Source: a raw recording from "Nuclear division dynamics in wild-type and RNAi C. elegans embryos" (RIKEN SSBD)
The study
A collection of 3D time-lapse recordings of early C. elegans embryos, either wild type (N2) or with one gene silenced by RNAi, made to measure nuclear division dynamics.

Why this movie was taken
It is one recording of many, not chosen for what it shows, and may be uneventful. One embryo is filmed after RNAi of tlk-1 (C07A9.3), which encodes a Tousled-like kinase. Imaging is label-free DIC: there is no fluorescent marker, and grey levels reflect optical relief, not the amount of any molecule. The six panels (three across, two down) are focal planes of the same embryo, 3.5 µm apart, in reading order, so a nucleus can pass from one panel to the next. Anterior is not marked. Scale 0.158 µm per pixel. There are 175 frames, 40 s apart, from 0 to 116.0 min of recording; time since fertilisation is not recorded. Each frame was shrunk and divided by its median brightness, so overall brightness changes over time are not informative. In this copy 93 frames are missing and black, so events falling in those gaps cannot be seen or timed exactly.

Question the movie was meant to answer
When, where and in what order do nuclei divide in an early embryo with tlk-1 silenced, and do these dynamics differ from wild type?

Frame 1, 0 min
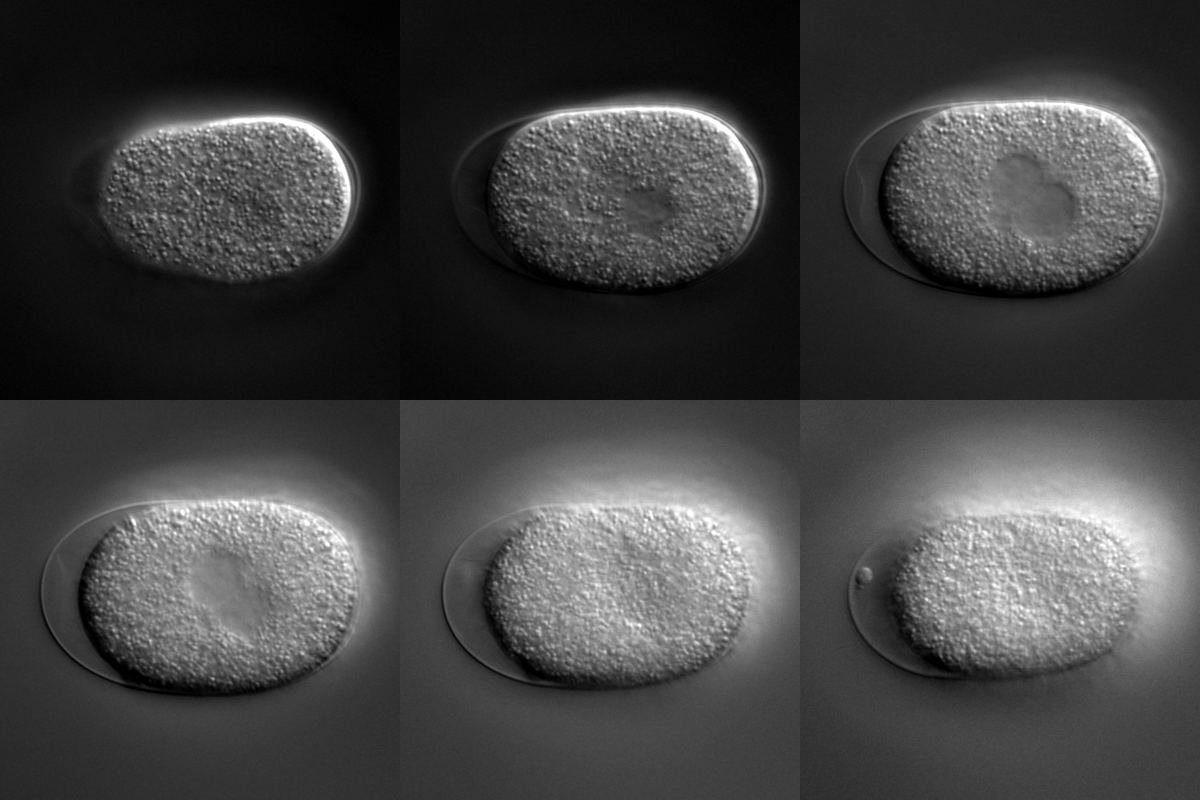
This is a one-cell *C. elegans* embryo, still undivided inside its eggshell, with the egg and sperm pronuclei together near the middle of the cell. Yolk granules and other organelles give the cytoplasm its DIC grain. The pronuclei exclude them, so they appear as two smooth, abutting lobes in the third plane and continue into the fourth. No cleavage furrow is present. The zygote is therefore past pronuclear meeting and probably close to first mitosis, although I cannot judge from this frame whether the nuclear envelopes are still intact. A small body in the fluid-filled space at one end is probably a polar body from meiosis, which suggests, without proving, that this end is anterior.

In wild type, sperm-derived centrosomes bring the pronuclei together, centre and rotate them, and build the first spindle. PAR polarity then shifts it posteriorly, giving a larger AB and a smaller P1; AB normally divides a few minutes before P1. Tousled-like kinases support chromatin assembly, and worm TLK-1 has been reported to activate the Aurora B kinase AIR-2, promoting chromosome segregation. Silencing tlk-1 thus tests whether nuclei divide on time, in order and cleanly. Nothing here yet looks clearly abnormal, and how strongly tlk-1 is depleted is unknown.

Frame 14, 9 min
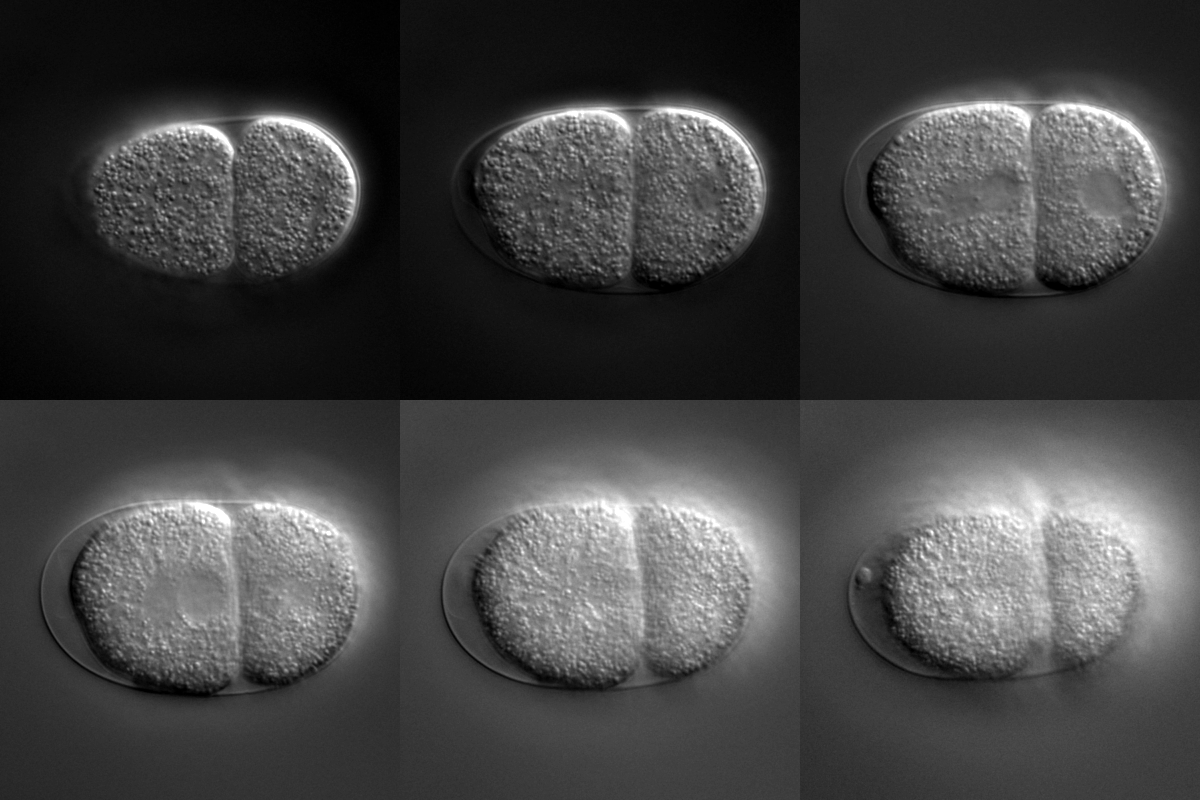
The zygote has completed its first mitosis and divided unequally into two cells. By 1 min the two pronuclear lobes had lost their sharp outlines and become one ragged clear area, probably as the nuclear envelopes broke down and the chromosomes joined a common spindle. By 3 min that area was smaller, fainter and about 2 µm further from the polar body, consistent with a spindle being pulled posteriorly by cortical dynein-dependent forces. At 5 min the zygote was in late mitosis: a granule-poor spindle zone stretched along the long axis through both halves while a furrow cut in, deeper from one side, probably driven by RhoA-activated actomyosin.

By 8 min a complete boundary separates a larger cell on the polar-body side from a smaller one, which strengthens their identification as AB and P1 and supports the provisional anterior assignment. Nuclei have re-formed in both: P1's as a smooth oval, AB's close to the new boundary. With tlk-1 targeted, division asymmetry and nuclear reassembly look broadly normal, but DIC would not exclude subtle chromosome missegregation.

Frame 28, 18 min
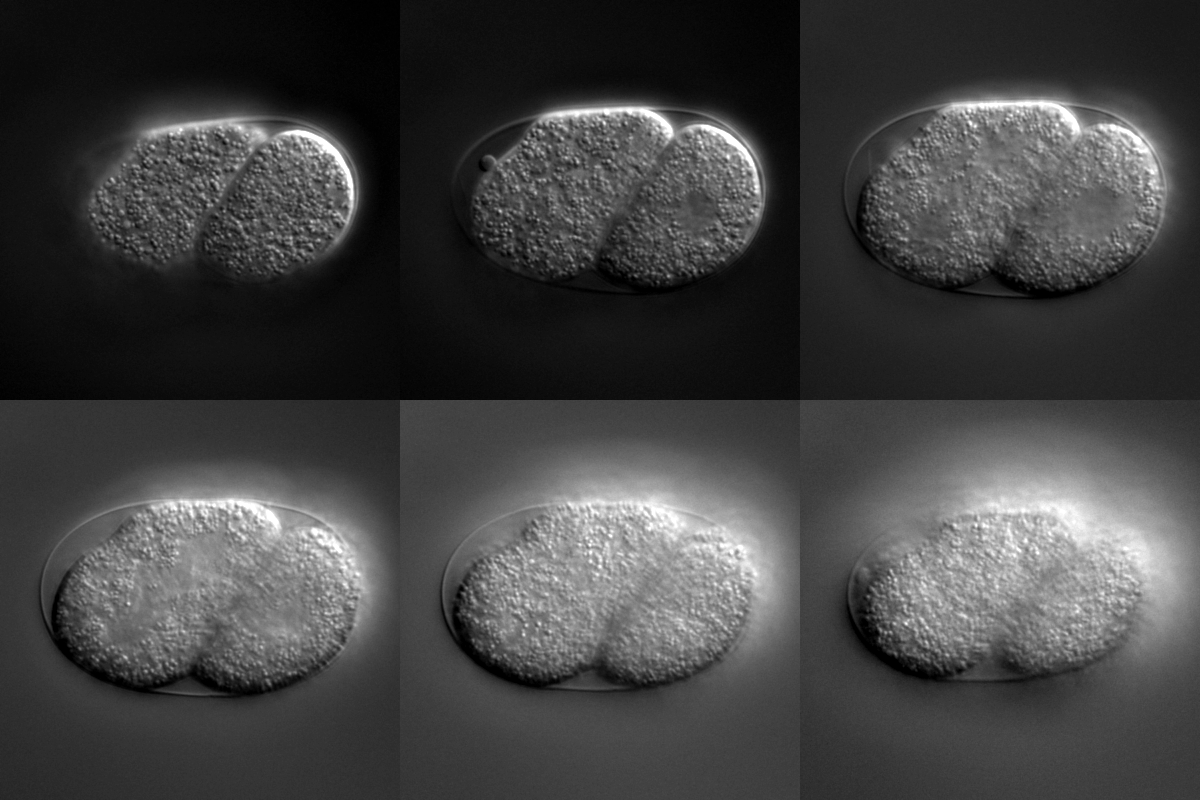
AB has entered mitosis ahead of P1, so the wild-type order is preserved with tlk-1 targeted. At 15 min both cells were rounded in late interphase or prophase, with large, sharply outlined nuclei; AB's had moved from beside the new boundary to the cell centre by 11–13 min, probably drawn there by its centrosomes and microtubules. By 17 min AB's envelope has broken down, and two granule-poor areas, probably asters, lie on opposite sides across the short axis, while P1's nucleus is still intact. So AB's spindle forms transverse to the zygote's spindle.

Within the next minute AB elongates obliquely, fitting anaphase with a skewing spindle. In wild type AB's spindle skews by about 38°, driven largely by chiral cortical flow [PMC7394549]; confinement in the eggshell probably contributes. The AB–P1 boundary tilts and P1 shifts. AB's end beside P1 should form ABp, the other ABa. P1's clear area now has a blurred edge, perhaps approaching or passing envelope breakdown.

In wild type, AB's lead reflects PAR-dependent enrichment of mitotic activators such as PLK-1 and a stronger replication checkpoint in P1. P1 lags here by only a few minutes at most.

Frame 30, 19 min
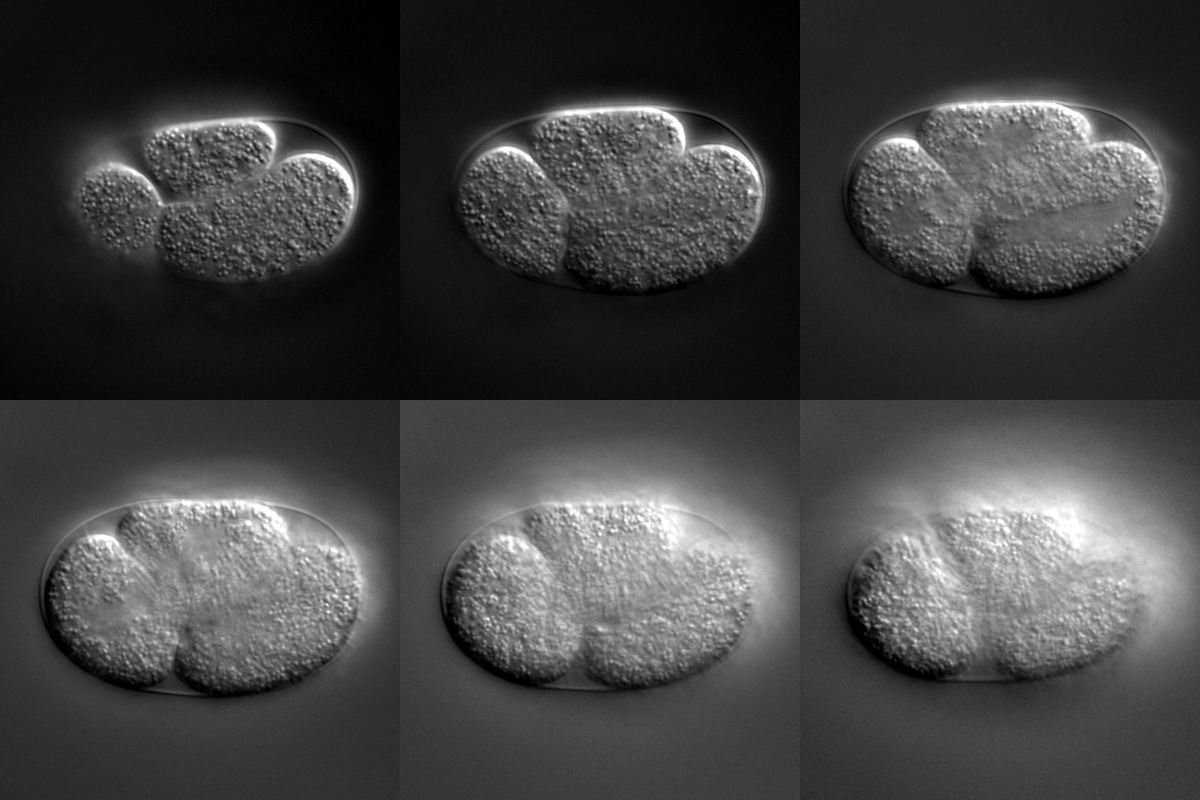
AB has completed cytokinesis while P1, still undivided, is well into mitosis. A boundary now cuts off ABa at the anterior end in every plane, and ABp sits along one long side, which makes that side dorsal if the anterior assignment holds. AB's oblique elongation at 18 min was therefore late mitosis, and its ring has closed within about a minute, probably by RhoA-driven actomyosin contraction. Clear areas in both daughters may be asters or re-forming nuclei; I see no sharp nuclear outlines.

P1 has lengthened beneath ABp until its front end touches ABa. Its rounded clear area has become a narrow band along the cell's long axis, so its nuclear envelope has broken down and a spindle, probably in anaphase, lies in its place. The front should become EMS and the rear P2.

P1 thus trails AB by only a few minutes, as in wild type; nothing here suggests that tlk-1 RNAi has stalled either division.

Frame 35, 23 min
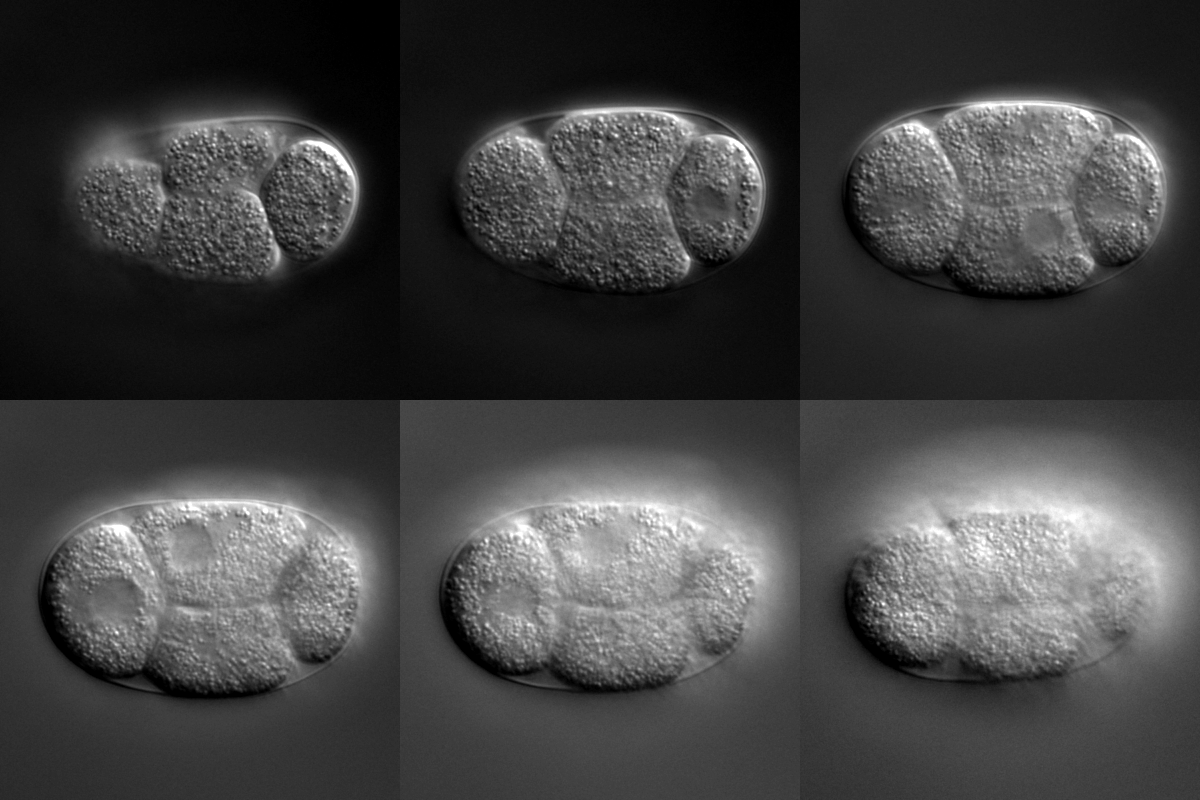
P1 has finished its unequal division, giving a four-cell embryo with a larger EMS ventrally and a smaller P2 at the posterior end. P1's narrow clear band at 19 min was therefore a late-mitotic spindle, and the cell was fully partitioned within the next few minutes, though I did not see the furrow close. The unequal split fits PAR polarity being re-established in P1.

All four cells have rebuilt single, rounded nuclei: P2's in the second plane, EMS's in the third, and those of ABa and ABp mainly in the fourth and fifth. EMS's nucleus lies toward P2 and ABp's toward ABa, near the boundaries that separated each from its sister.

The cells form the usual diamond, with P2 touching both ABp and EMS. In wild type these contacts carry Notch signalling to ABp and Wnt/Src signalling to EMS. With tlk-1 targeted, I see no extra nuclei or failed cytokinesis, although small segregation errors could escape DIC.

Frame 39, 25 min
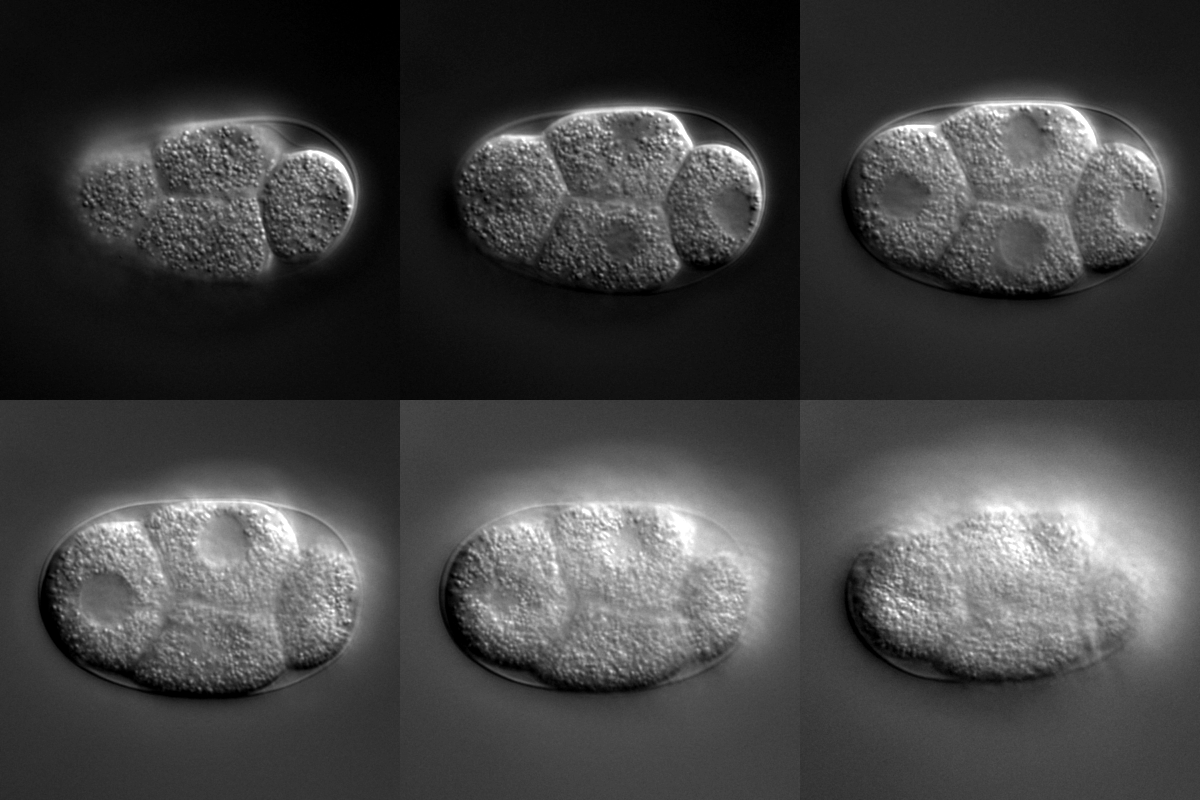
All four cells are in interphase, and their newly formed nuclei are enlarging and moving away from the sites of the last divisions. EMS's nucleus starts near P2 and moves to the cell centre, growing visibly. ABp's leaves the ABa side, passes mid-cell and becomes clear in the third plane. ABa's also becomes visible there, whereas P2's shifts away from EMS until it lies against the posterior cortex. In early worm embryos, nuclei move with their attached centrosomes under microtubule and dynein forces, so that is the probable motor here. Growth fits import of nuclear proteins and chromatin decondensation.

ABp also becomes more compact and dome-like, opening fluid-filled space beside P2, which suggests changing cortical tension and contacts.

These cycles have essentially no gap phases, so DNA replication is probably under way, when a Tousled-like kinase would be expected to support chromatin assembly. Despite tlk-1 RNAi, each nucleus remains single and smooth, with no visible failure to expand; replication itself is invisible in DIC.

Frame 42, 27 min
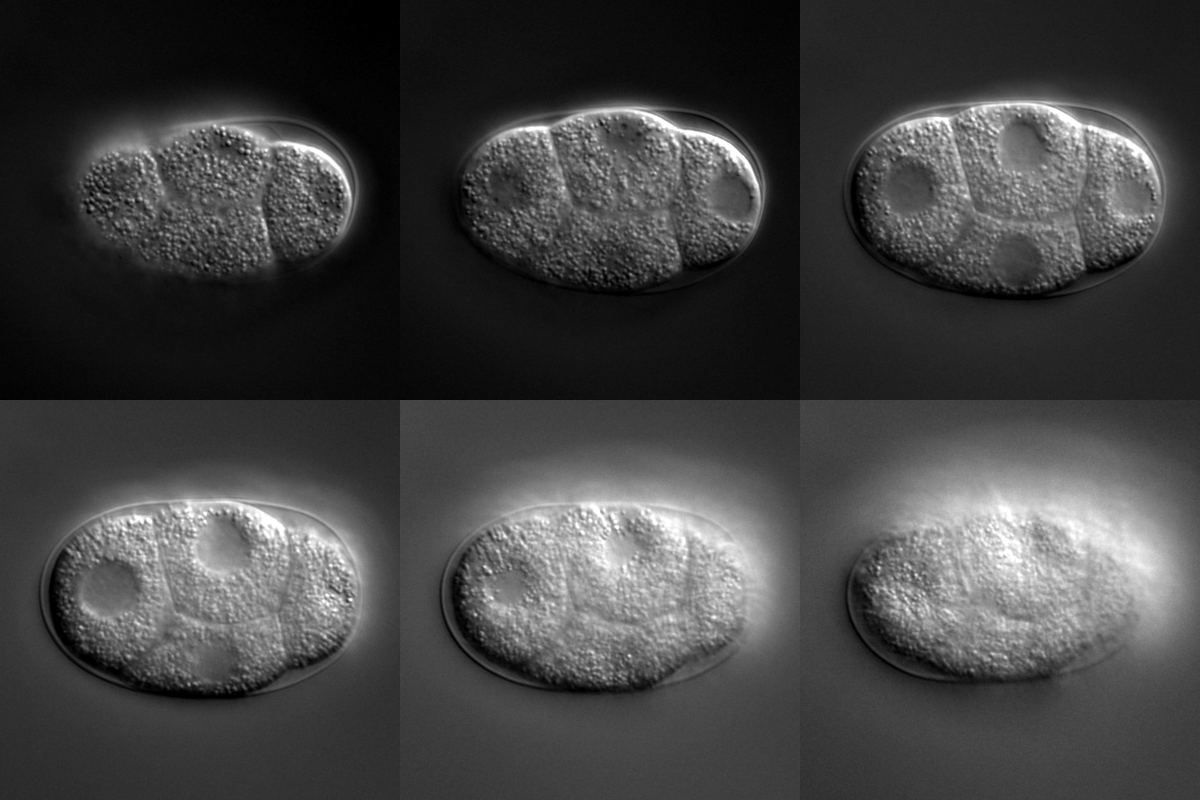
The four cells remain in interphase or early prophase while they press more closely together. ABp rounds out dorsally and bulges into EMS, making their shared boundary convex toward EMS and flattening EMS against the ventral shell. P2 also spreads against ABp and EMS, so the ABp–P2 contact lengthens and much of the fluid-filled notch beside it closes. Relaxing cortical tension after cytokinesis, together with cadherin-based adhesion, probably drives this compaction within the eggshell. The notch noted at 25 min was therefore transient. In wild type, ABp and EMS receive Notch and Wnt/Src signals across these P2 contacts, although signalling itself is not visible here.

EMS's nucleus shifts ventrally and deeper, leaving the second plane and appearing in the fourth, probably carried partly by the cell's deformation. P2's nucleus stays against the posterior cortex. ABa and ABp keep large, sharply outlined nuclei, so about 8 min after AB's division neither has visibly broken down its nuclear envelope. This alone does not indicate a tlk-1 delay.

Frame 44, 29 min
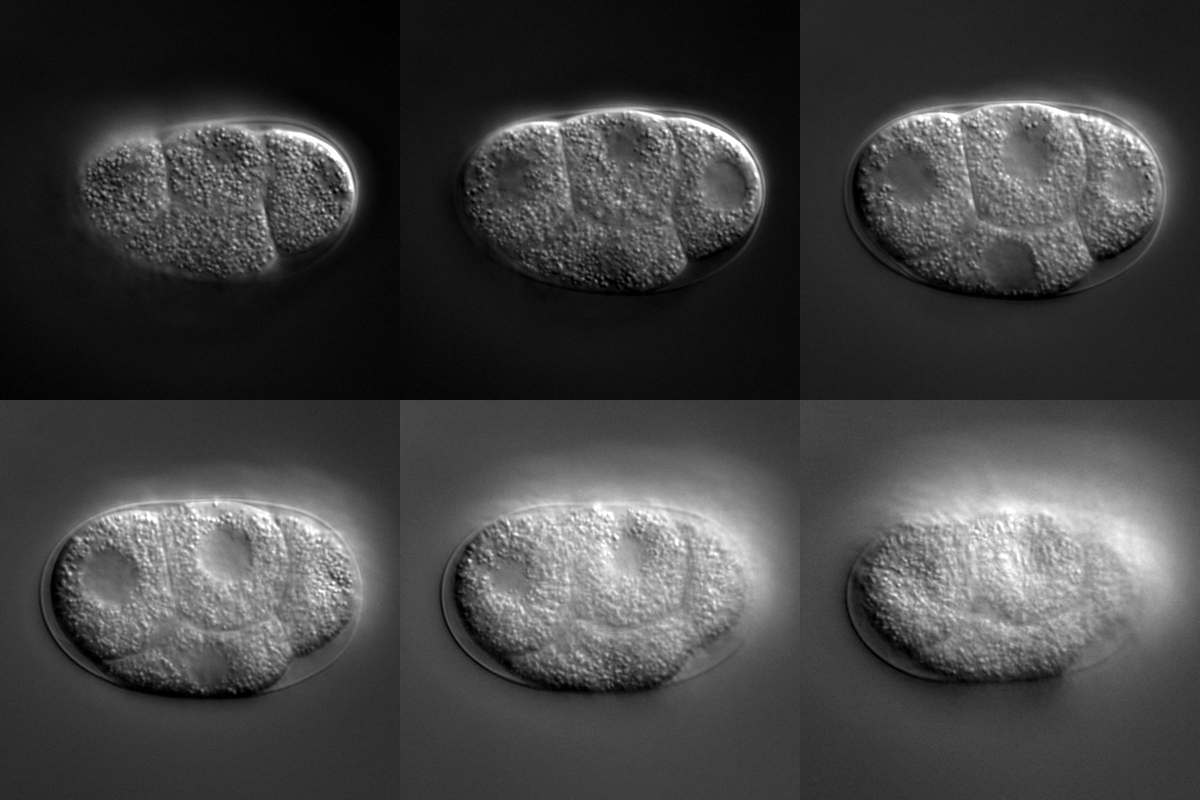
ABa and ABp appear to be approaching mitosis together, while EMS and P2 remain in interphase. Between 28 and 29 min their large nuclei soften slightly in the third plane, with granules crowding their margins, but both stay clearly bounded in the fourth. Their envelopes are therefore still essentially intact, which fits prophase: CDK1 and PLK-1 will have to loosen pores and lamina before the spindles can reach the chromosomes.

Clear areas in both cells span several planes, with ABp's more evident in the second. Centrosomes and their asters may lie above and below each nucleus, readying spindles along the left–right axis, roughly the viewing direction. In wild type, ABa and ABp initially divide across this axis.

P2 keeps a round, bounded nucleus. EMS's looks angular at 29 min between ABp and the ventral cortex. Squeezing or a slightly different section through the nucleus could each produce that, and one time point cannot separate them. A ventral notch between EMS and P2 deepens, so the earlier tightening is not uniform. With tlk-1 targeted, AB's daughters still look the most advanced and remain synchronous.

